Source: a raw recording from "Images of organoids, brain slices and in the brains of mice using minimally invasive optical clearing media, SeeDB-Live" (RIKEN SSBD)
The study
The authors use SeeDB-Live, an isotonic albumin-containing medium that raises the extracellular refractive index to about 1.363 to reduce light scattering in living tissue. The collection covers organoids, brain slices and mouse brains.

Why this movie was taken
It is one of two in vivo voltage-imaging excerpts (layers 2/3 and 5), both after treatment; neither is an untreated control. Living C57BL/6N mouse, primary somatosensory cortex, 200 µm deep, one two-photon plane (920 nm) through a cranial window, after 1-2 h of SeeDB-Live. Excitatory neurons (AAV, CaMKII-Cre) express soma-targeted JEDI-2P-Kv, which dims on depolarisation. Left: lightly smoothed fluorescence. Right, same field: dimming against a 15-frame running median (black 4% or less, white 20% or more); bright means brief depolarisation or noise. It is blurred and multiplied by the mean image, so fine shapes come from that image; slow changes are removed. Each panel 109 x 117 µm, 0.456 µm per pixel. A selected excerpt, frames 321-780 of about 5,000, unbinned; rate only 'above 113 Hz' (at most 8.8 ms per frame). An action potential is shorter than one frame. Faint flicker can be photon noise or residual motion; bleaching and focal drift are uncorrected. No stimulus is recorded; wakefulness unknown.

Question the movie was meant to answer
Can brief voltage signals be detected in individual layer 2/3 neurons in the treated living cortex, and if so, where and when?

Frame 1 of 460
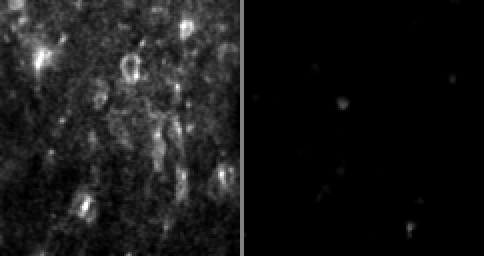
Pyramidal neurons in layer 2/3 of the living mouse's somatosensory cortex carry JEDI-2P-Kv in their plasma membrane. The sensor couples a voltage-sensing domain to a GFP-type fluorophore, so depolarisation changes its shape and dims it, while the Kv tag concentrates it on the soma and proximal dendrites. The neuron in the upper middle shows this as a membrane ring around an unlabelled interior, mostly nucleus. A smaller, fainter ring lies next to it, and the elongated profiles below are probably proximal dendrites or grazed somata. The brightest cells may express more sensor or hold some inside, and brightness alone does not report their voltage.

These neurons typically rest well below threshold, sum synaptic input and, in other recordings, fire sparsely. The experiment asks whether single cells' brief depolarisations can be resolved after SeeDB-Live treatment. An action potential outlasts neither a frame nor its neighbours, so a spike would appear as a partial dip, usually in one frame.

At this moment most neurons show no fast depolarisation. The dimming map has a modest signal over the smaller ringed neuron and another over a faint process near the lower edge. Either could be a real depolarisation, but one frame cannot exclude photon noise or motion.

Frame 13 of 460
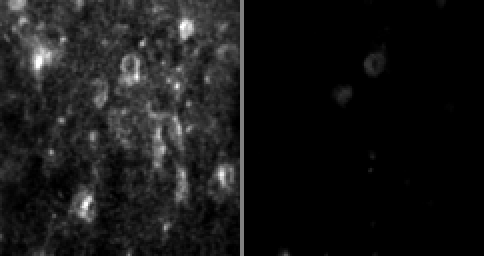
The ringed neuron has just depolarised strongly, most likely by firing an action potential or a few within one frame, and by frame 13 it is nearly back. At frame 12 its membrane ring fades by about a fifth and dimming is at or near saturation around the whole soma, though the cell was bright at frame 11, at most 8.8 ms earlier. The ring outline in the map is inherited from the mean image, so the evidence is that the dimming covers the whole soma and is visible in the fluorescence too. A depolarised soma is nearly isopotential, so its sensor should dim together, whereas photon noise tends to make scattered specks. Other bright neurons hold steady, which argues against a field-wide shift in focus. A short process above the soma dims in the same frame and could be one of its dendrites.

The weak ring left at frame 13, about a 6% dip, is probably the end of the same event: residual depolarisation, though it is not far above noise in one frame. The smaller neighbour's patch at frames 1 and 13 is within the noise of that dim cell, so it does not show shared input. A weak signal over the lower bright neuron at frame 9, gone by frame 11, is also within noise.

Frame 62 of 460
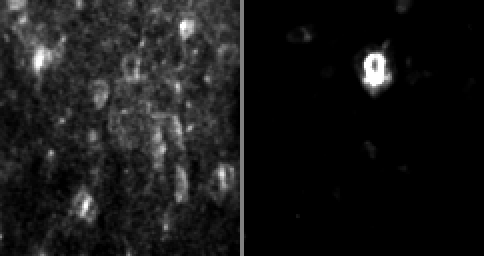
The ringed neuron fires again, most likely with an action potential or a few within the frame. Its membrane ring visibly fades in the fluorescence itself, by about 27%, and dimming reaches the top of the map's range (20% or more) around nearly the whole soma and its base, with a weaker signal along the thin process above, possibly a proximal dendrite. One frame earlier, at most 8.8 ms, the cell was bright, and it shows no soma-wide dimming after its event at frames 12-13. The two firing events are therefore 50 frames, at most about 0.44 s, apart.

Nearby somata keep their brightness and position, so motion or a focus shift is unlikely, and photon noise would not dim an entire soma this much. The smaller neighbour stays silent, so the two cells are not firing together here. In other recordings JEDI-2P-Kv spikes in layer 2/3 neurons dim the soma by about 28% and recover within a millisecond or so (PMC13082015), so a dip of this size fits a spike caught close to its peak. Only the next frames can separate one spike from a burst or a longer depolarisation.

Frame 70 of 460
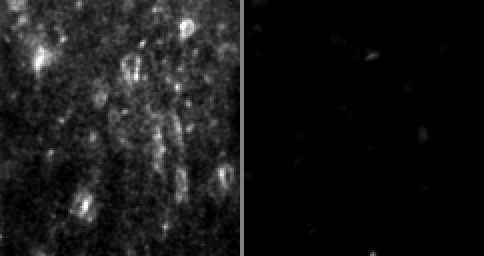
The ringed neuron's depolarisation ends within a single frame: its membrane is bright again at frame 63, at most 8.8 ms later. That argues against a prolonged depolarisation and fits one spike, or perhaps a few spikes packed into one frame. At frame 63 a second cell, a narrow neuron low in the field and about 57 µm away, dims strongly along its whole length while the ringed neuron is quiet. Its long, ring-like membrane outline suggests a soma cut near its edge, although a thick dendrite is possible.

After quiet frames at 64-68, both dim together at frame 69 and are back by frame 70. The narrow neuron's second dip is again at full strength. The ringed neuron's is weaker and strongest toward its base, with the top of the soma barely dimmed, perhaps because the spike started as the scan crossed the soma. Other bright cells hold steady, making field-wide motion unlikely.

The two have now fired close together twice within about 60 ms. Shared excitatory input or network up-state drive is a reasonable guess, but two near-coincidences cannot exclude chance or show a connection between them.

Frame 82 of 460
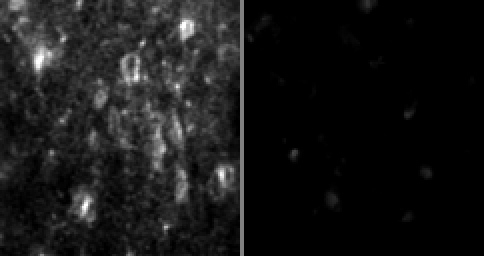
The narrow low neuron depolarises sharply a third time and recovers, most likely by firing an action potential or a very brief burst. At frame 80 its membrane fades by nearly 30% and dimming reaches the top of the map's range along the whole profile, as at frames 63 and 69. It was bright at frame 79 and is almost fully back at frame 81, so the strong depolarisation lasted less than about 18 ms. Three such events fall within 17 frames, at most 0.15 s, which fits a short period of stronger excitatory drive.

A weaker signal covers the lower end of the slender process just above, as at frame 69, and could be its proximal dendrite, but the process was quiet at frame 63 and faint signals there at frames 70 and 76 make that link uncertain.

The ringed neuron keeps its brightness at frame 80, so this event is neither field-wide motion nor joint firing with it, unlike frame 69. Firing together is therefore not obligatory, perhaps because synaptic input or distance from threshold differs between the cells. A faint dimming over the ringed soma at frame 81 is about 8%, too weak to call a spike. The small, scattered signals at frame 82 are no stronger than the usual flicker.

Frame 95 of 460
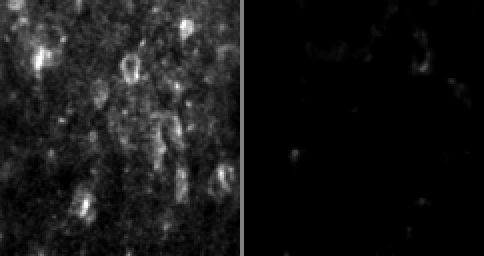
The ringed neuron probably depolarises modestly at frame 94, in an otherwise quiet interval. Its soma dims by about 10% from top to base, roughly four times its usual frame-to-frame noise, and the map shows the whole ring; it is near baseline at frame 93 and again at 95. The right elongated profile and other dim labelling below flicker in the same frame, and the field as a whole darkens by about 1%, so part of this could be an optical change. A spike caught late in its recovery, or a brief subthreshold depolarisation, would both look like this.

The narrow low neuron stays bright in every frame, with no soma-wide dimming after its three events at frames 63, 69 and 80. Pauses like this fit the sparse firing of layer 2/3 pyramidal cells in other recordings (PMC6370338), when excitatory drive is weak or inhibition holds cells below threshold.

The faint curved outline beside the bright neuron near the top at frame 95 is patchy and new, so noise is likely. A weak dip in the neuron at the right edge at frame 91 is within noise.

A faint arch now links the tops of two elongated profiles, about 8 µm apart. They may be opposite sides of one soma rather than separate processes; consistent joint dimming would support that.

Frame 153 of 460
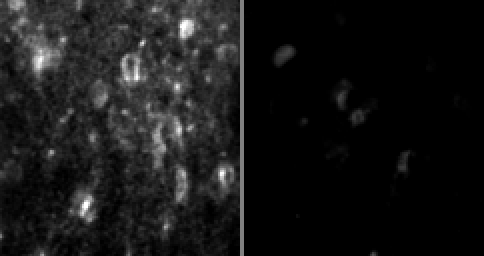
Several neurons dim modestly at frame 153, after a stretch of at most 510 ms in which neither the ringed nor the narrow low neuron dims across its soma in any frame. Both therefore probably stay below threshold here, although a spike falling between two passes of the scan over a soma could escape. The bright neuron at upper left dims by about 8% across its broad core, roughly four times its own noise, and its fluorescence is visibly lower than at frame 143. It collects many photons, so shot noise alone is an unlikely cause. The paler oval neuron below the ringed one dims too, partly, with a small patch over dim labelling beside it, but both are within the range of their usual flicker.

The ringed neuron stays bright, so any shared input does not drive it comparably. A subthreshold depolarisation of the upper-left neuron, or a spike caught late in its recovery, is a reasonable guess. The tissue does not shift sideways in this frame and the field does not darken, so motion is less likely than a local change, but a single dip cannot settle it.

The lower part of the left elongated profile also dims, while its right partner does not. This gives no support to my suggestion that they are two sides of one soma.

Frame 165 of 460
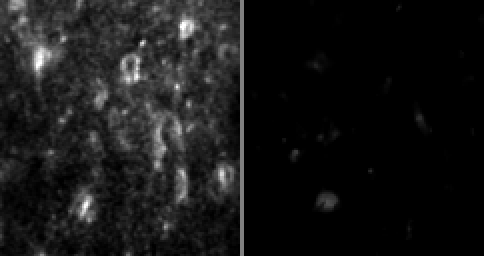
The two active neurons both fire in this interval, three frames apart. The narrow low neuron goes first: at frame 161 its membrane fades by about 27% and the map saturates along nearly the whole profile, much as at frames 63, 69 and 80, while neighbouring somata hold steady. It was bright at frame 160, at most 8.8 ms earlier. The ringed neuron follows at frame 164, when its whole soma dims by about 16% and the process above it dims too; it is bright at 163 and again at 165. One action potential each, or a few within the frame, is the likely cause.

This is the third time that the pair has fired within about 30 ms of each other, after frames 62-63 and 69, and now the narrow neuron leads. A changing order fits shared excitatory input better than one cell driving the other, though chance is not excluded.

The narrow neuron keeps a weak dimming, about 6%, along its length at frame 162. It is small but covers most of the cell, so a brief residual depolarisation is possible.

The upper-left neuron's dip at frame 153 is gone by frame 155. The lower left elongated profile dims weakly at frames 157 and 159, perhaps subthreshold depolarisation, although local motion could do this. The lower bright neuron's patch at frame 165 is within noise.

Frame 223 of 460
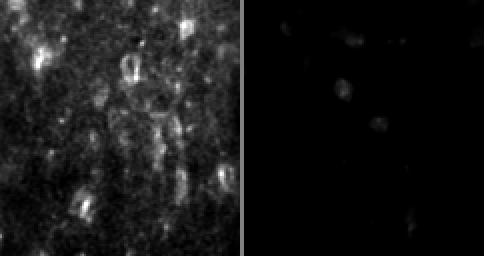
Neurons in this patch of layer 2/3 fall quiet over this interval of at most 510 ms. The ringed neuron and the narrow low neuron, which both fired just before it, keep bright membranes in every frame, with no soma-wide dimming. Excitatory drive has probably weakened, or inhibition holds the cells below threshold, although a spike falling between two passes of the scan could escape. The lower bright neuron's patch at frame 165 does not return.

The strongest signal comes from the pale oval neuron, which dims by about 11% over most of its soma at frame 176 and more weakly at frame 223. A brief depolarisation is possible at 176. However, the cell is dim and its brightness flickers both up and down from frame to frame, so photon noise weighs heavily, and the weaker dip at 223 is well inside that flicker.

At frame 194 a signal covers only the arch's left shoulder, without either elongated profile dimming along its length. This still does not show that they belong to one soma.

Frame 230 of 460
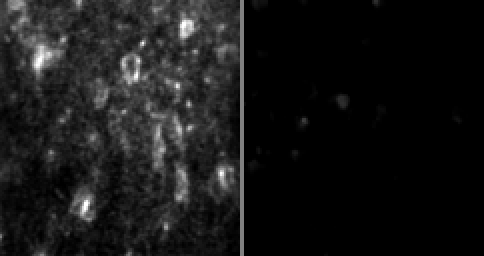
The ringed neuron fires again, most likely a single action potential or a few spikes within one frame. Its membrane fades visibly at frame 229, by about a quarter, with the map saturated around nearly the whole soma. It is quiet at frame 228 and bright again at 230, so both onset and recovery take at most about 9 ms each. Neighbouring somata hold steady, so a focus shift is unlikely. A dip as deep as those at frames 12 and 62 suggests the sensor still reports large depolarisations in this cell.

The short process above the soma dims more weakly in the same frame, as it did at frames 12, 62 and 164. That repeat makes a proximal dendrite of this neuron more likely, though the plane shows no clear junction.

The narrow low neuron does not dim within several frames of it, so the earlier near-coincidences were not obligatory coupling.

The pale oval neuron's dip at frame 223 fades by 224, and small patches return at 225 and 230. This flicker favours photon noise over depolarisation.

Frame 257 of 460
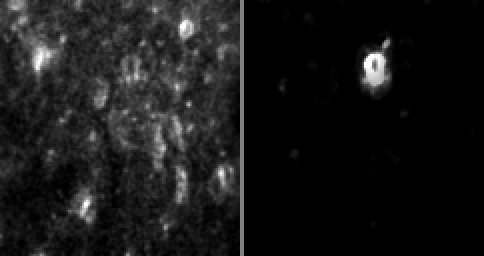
The ringed neuron most likely fires again at frame 257, with one action potential or a few spikes inside the frame. Its membrane ring nearly disappears into the background and the map is at or near saturation around the whole soma, though it was near baseline at frame 256, at most 8.8 ms earlier. This is 28 frames, at most about 0.25 s, after its event at frame 229, with no soma-wide dip between; recovery is not yet seen. The short process above the soma dims with it, as at frames 12, 164 and 229, strengthening its reading as this cell's proximal dendrite.

The narrow low neuron dims moderately, by about 9-10%, at frames 252 and 253: first in its lower two-thirds, then along most of its length, and it is back by 254. A dip that is shallower than its spike-like events but lasts two frames suggests a brief subthreshold depolarisation more than a spike, although a spike caught as it began or ended is possible. The ringed neuron did not dim then and fired four frames later, so the two were close but not synchronous.

The lower bright neuron's outline looks softer, perhaps from slight focus drift, but neighbours of the ringed neuron hold steady, so drift cannot explain its sharp dip.

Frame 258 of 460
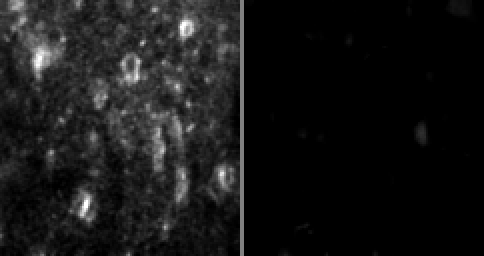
The ringed neuron repolarises within one frame: its membrane ring is bright again at frame 258, at most 8.8 ms after it had almost vanished, and its map is quiet. As after frames 62 and 229, so rapid a return fits one action potential, or a few packed into a frame, better than a sustained depolarisation. Underneath, sodium-channel inactivation and potassium efflux probably pull the membrane back toward rest. Any afterhyperpolarisation would be missed by the map, which shows only dimming.

The short process above the soma goes quiet in the same frame. It therefore follows the soma in both onset and recovery, as expected of this cell's proximal dendrite.

The right elongated profile now dims weakly over part of its length while the left one does not; this is no stronger than the usual flicker. The lower bright neuron's outline is crisp again, so its softness at frame 257 was brief motion or noise rather than the focus drift I suggested.

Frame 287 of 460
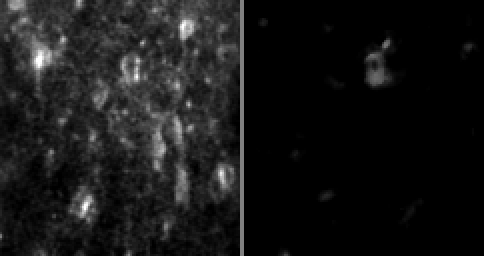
The ringed neuron depolarises again at frame 287, but more weakly than in its full-strength events at frames 12, 62, 229 and 257. Its soma dims by about 10% on average, most at its upper rim and toward the base, and the sides of the membrane ring stay fairly bright. It was quiet at frame 286, so the onset takes at most about 9 ms; recovery is not yet seen. An action potential poorly timed against the scan is likely, since this sensor recovers within a millisecond or so of a spike in other recordings (PMC13082015), though a fast subthreshold depolarisation could look the same. Neighbouring somata hold their brightness, which argues against a focus shift.

The process above dims with the soma again, further supporting a proximal dendrite. Its signal, with dimming at the soma's top, means a spike beginning midway through the scan, my guess for frame 69, does not easily explain this one.

The last three events are each at most about 0.26 s apart, with no other soma-wide dip between them. Slow, recurring excitatory drive is a possible cause, but two intervals cannot establish rhythm, and the earlier gaps ranged from 7 to about 100 frames. The weak patches in dim labelling at frames 273 and 282 do not persist and resemble noise.

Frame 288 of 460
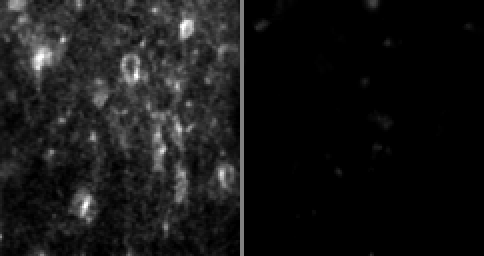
The ringed neuron repolarises within one frame. Its membrane ring is bright and complete again at frame 288, at most 8.8 ms after its moderate dip, and no dimming remains above the map's 4% threshold over the soma. This rapid return makes an action potential that fell awkwardly within the frame more likely than a synaptic depolarisation, because somatic synaptic potentials in cortical pyramidal cells usually decay over 10 ms or more. A small synaptic tail could still lie below threshold, so the subthreshold reading is weakened but not excluded.

A faint patch stays over the process above the soma, the probable proximal dendrite. It might be slightly slower dendritic repolarisation, but it is no stronger than the scattered patches over other dim labelling, so I would treat it as noise.

The other bright neurons hold steady through the dip and recovery, so this neuron probably depolarised without its neighbours firing alongside it.

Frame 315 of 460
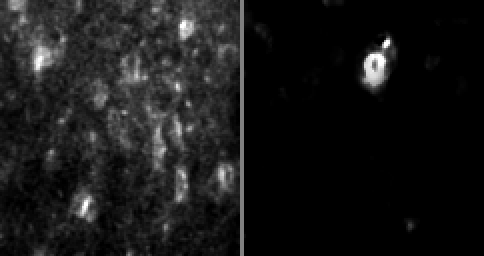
The ringed neuron fires again at full strength, most likely one action potential or a few within the frame. At frame 315 its membrane fades to broken fragments and dimming reaches or nears saturation around the whole soma, though it was bright and quiet at frame 314, at most 8.8 ms earlier. Neighbouring somata hold steady, arguing against a focus shift; recovery is not yet seen.

The process above the soma dims with it again, and now as deeply as the soma, saturating the map. That fits a spike spreading into a proximal dendrite, although its timing within the scan could also set the strength.

The last four events, at frames 229, 257, 287 and 315, are 28, 30 and 28 frames apart, or roughly 4 Hz or slightly faster, and no other soma-wide dip falls between them. Membrane oscillations near 5 Hz occur in layer 2/3 neurons of awake mouse visual cortex viewing familiar stimuli (PMC8018737), so a short run of rhythmic drive is a possible guess. Three intervals remain few, and the cell's earlier events, at frames 12, 62, 69 and 164, were not so spaced. The other neurons show only weak, fleeting patches, so no shared rhythm in their firing is evident.

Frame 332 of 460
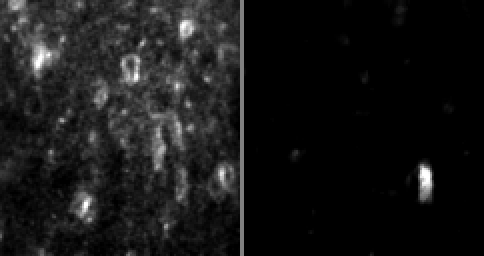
The narrow low neuron depolarises sharply at frame 332, most likely firing one action potential or a few within the frame. Its membrane fades by about a fifth and dimming reaches or nears saturation along nearly the whole profile, as at frames 63, 69, 80 and 161. It was near baseline at frame 331, so the onset takes at most about 9 ms; recovery is not yet seen. The right-edge neuron beside it and the ringed neuron hold steady, arguing against motion.

The slender process above does not dim with it, which weakens my frame-80 suggestion that this is its proximal dendrite.

The ringed neuron had largely recovered by frame 316, one frame after its spike-like event, and shows no soma-wide dimming since. The two neurons therefore fire separately here, 17 frames apart, unlike the near-coincidences at frames 62-63, 69 and 161-164; their input is at most partly shared. The narrow neuron's events are irregular: three within 17 frames, then gaps of 81 and 171 frames with only the moderate dip at 252-253 in between. That looks more like intermittent drive than a rhythm.

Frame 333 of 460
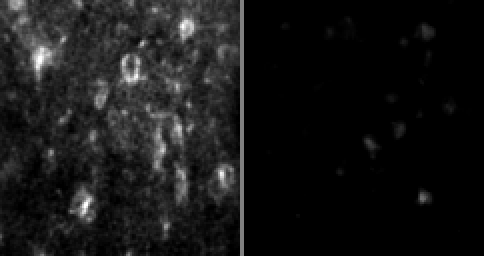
The narrow low neuron repolarises over most of its length within one frame: its membrane outline is visible again at frame 333, at most 8.8 ms after the strong dip, and the map is quiet over its upper and middle parts. So fast a return fits one action potential, or a few packed into a frame, better than a sustained depolarisation. It recovered just as quickly after its events at frames 63, 69, 80 and 161.

A moderate patch of dimming remains at its lower end. Its position is probably noise, because residual depolarisation should spread over a nearly isopotential soma. Yet after each of its five spike-like dips the cell as a whole stays about 3-6% below baseline for one frame, a small but consistent shortfall. The sensor itself recovers within a millisecond or two (PMC13082015), so a brief afterdepolarisation, or the synaptic depolarisation that triggered the spike, probably outlasts it.

The ringed neuron stays bright and quiet, so the event remains confined to the narrow neuron. Weak patches over other cells and dim labelling resemble the usual flicker.

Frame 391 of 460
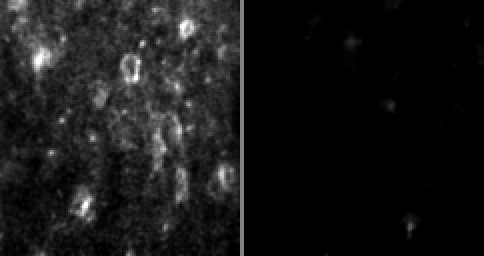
Neurons in this patch probably rest below spike threshold over these at most 510 ms. The ringed, narrow low and lower bright neurons show no spike-like, soma-wide dimming in any frame. The ringed neuron's suspected 4 Hz rhythm therefore does not continue: its next events would have fallen near frames 343-345 and 371-375, and its membrane stays bright through both. Either the rhythmic drive faded, or the even spacing of four events was chance; a spike falling between two passes of the scan could escape, but two in a row would be needed.

The pale oval neuron dims modestly at frame 372 and by about 10%, over part of its soma, at 387. A subthreshold depolarisation is possible, but the cell is dim and brightens by as much at other moments, which favours noise.

At frame 391 the faint process near the lower edge dims in both fluorescence and map. It also signalled at frame 1 and more strongly at 386, so brief dendritic depolarisation is possible, but such a small profile could equally lose light through noise or slight motion.

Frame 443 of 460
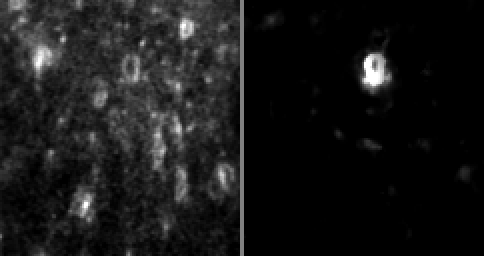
The ringed neuron fires again at full strength, most likely one action potential or a few within the frame, after a silence of 128 frames, at most about 1.1 s. At frame 443 its membrane ring dims but stays traceable, and dimming reaches or nears saturation around almost the whole soma and its base. It was bright at frame 442, so the onset takes at most about 9 ms; recovery is not yet seen. Neighbouring somata, including the narrow low neuron, hold steady in this frame. The process above dims only faintly, within its noise.

No soma-wide dip occurs in any frame between 315 and 443, so the regular spacing of frames 229-315 did not persist. A drifting or intermittent rhythm remains possible, but a brief run of evenly spaced firing by chance is as likely. At frame 400 only the top of the soma dims modestly. That could be the tail of a spike caught early in the scan, if scanning runs downward, but noise is equally possible.

The lower bright neuron's patch at frame 417 is weak and gone by 426, so it is probably noise.

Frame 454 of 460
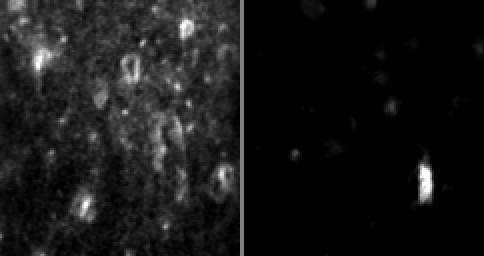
The narrow low neuron fires twice in this interval. The first event, at frame 444, comes one frame after the ringed neuron's and is its deepest: the membrane fades by about a third along its whole length, and a dimming of roughly 9% remains at frame 445. It was bright at frame 443. The second, at frame 454, dims it by about a quarter, again with the map at or near saturation along nearly the whole profile; it was near baseline at frame 453, at most 8.8 ms earlier, and recovery is not yet seen. Each is most likely one action potential or a few within the frame. The right-edge neuron beside it holds steady, which argues against motion.

The ringed neuron is largely back by frame 444 and does not dim at 454. The pair has now fired within one frame of each other three times, at frames 62-63, 69 and 443-444, and within three frames at 161-164. That is more often than expected if their events were unrelated, so shared, intermittent excitatory input is the better guess. The narrow neuron also fires alone, at frames 80, 332 and 454, so the link is loose, and since either cell may lead, nothing shows that one drives the other. Its two events 10 frames apart resemble the cluster at frames 63-80.

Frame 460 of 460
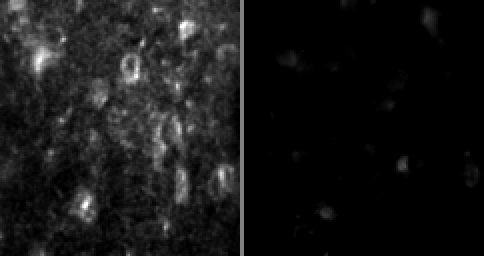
The narrow low neuron repolarises from its spike-like dip within about one frame: its membrane is visible again at frame 455, about 7% below baseline, and its map is quiet from 456 onward. This again fits one action potential, or a few packed into a frame. A one-frame shortfall of about 3-9% follows all seven of its strong dips, so although each is near noise, a small afterdepolarisation or the underlying synaptic depolarisation is probably real.

At frame 460 several bright neurons and the left elongated profile's lower end dim weakly together. Shared subthreshold input could do this, but some outlines also change slightly, so motion or a focus shift is at least as likely. The ringed neuron stays bright throughout.

Across this excerpt, the ringed and narrow neurons thus give strong, brief, soma-wide signals that fit spikes. Some are confined to one cell, but four of the narrow neuron's seven fall within three frames of one in the ringed neuron. Most other cells give only ambiguous signals. Without an untreated control, this shows detection in treated cortex, not improvement by SeeDB-Live.

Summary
Layer 2/3 excitatory neurons sum synaptic input and fire when their membrane crosses threshold. Membrane-bound JEDI-2P-Kv changes shape on depolarisation and dims, so a spike appears as a brief soma-wide loss of fluorescence. Over at most about 4 s, the ringed neuron dims strongly, by 16-27%, at frames 12, 62, 69, 164, 229, 257, 315 and 443 (at most about 0.1, 0.55, 0.6, 1.4, 2.0, 2.3, 2.8 and 3.9 s), with weaker dips of about 10% at 94 and 287. The narrow low neuron dims by 19-33% at frames 63, 69, 80, 161, 332, 444 and 454 (at most about 0.55, 0.6, 0.7, 1.4, 2.9, 3.9 and 4.0 s), with a moderate two-frame dip at 252-253. Each strong dip is largely over one frame later, which fits an action potential, or a few within a frame, better than a sustained depolarisation. A small dimming, averaging about 3% in the ringed and 5% in the narrow neuron, remains for one frame and is probably residual depolarisation. Most other cells give only weak signals, so they were probably below threshold or too noisy to read. Spike counts are still minimums: the sensor recovers from a spike within about 1-2 ms in other recordings, and slow sampling misses many (PMC13082015).

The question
The movie answers it: brief voltage signals are clearly detectable in two individual neurons, about 57 µm apart. Both show soma-wide dimming in fluorescence and map, many times their frame-to-frame noise, while neighbours hold steady, which argues against field-wide motion. Frames 63, 230, 258 and 333 show rapid recovery. No third cell gives a convincing spike; the upper-left neuron at 153 and the pale oval neuron at 176 are the best weak candidates.

Action potentials are the likely cause, but spikes shorter than a frame cannot be counted or confirmed without electrical recording. Weak signals at frames 1, 95 and 460 remain ambiguous. With no untreated control, nothing here shows that SeeDB-Live improved detection.

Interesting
First, the two neurons tend to fire close together: at 62 and 63, both at 69, and at 443 and 444, with 161 and 164 slightly further apart. Three of the narrow neuron's seven events fall within one frame of the ringed neuron's, which chance alignment would give in well under 1% of shuffles. Either cell can lead, and the narrow neuron also fires alone (80, 332, 454), so shared intermittent input is a better guess than a direct connection. Confidence is moderate, since events are few and the excerpt was selected. Cross-correlating the full 5,000 frames, then paired recordings, would test it.

Second, the ringed neuron's events at 229, 257, 287 and 315 are 28-30 frames apart, roughly 4 Hz or slightly faster. Brief rhythmic drive could time them, but the cell is silent at the next predicted times and its earlier events are irregular. Confidence is low. Analysing all frames against shuffled spike times, ideally with local field potential, would test it.

Third, the process above the ringed soma dims with most of its events (12, 164, 229, 257, 287 and 315) and recovers with it at 258. It is probably this cell's proximal dendrite, invaded by the spike. Confidence is moderate, since no junction is seen. A z-stack or single-cell dye fill would settle its identity, and fast line scans its timing.

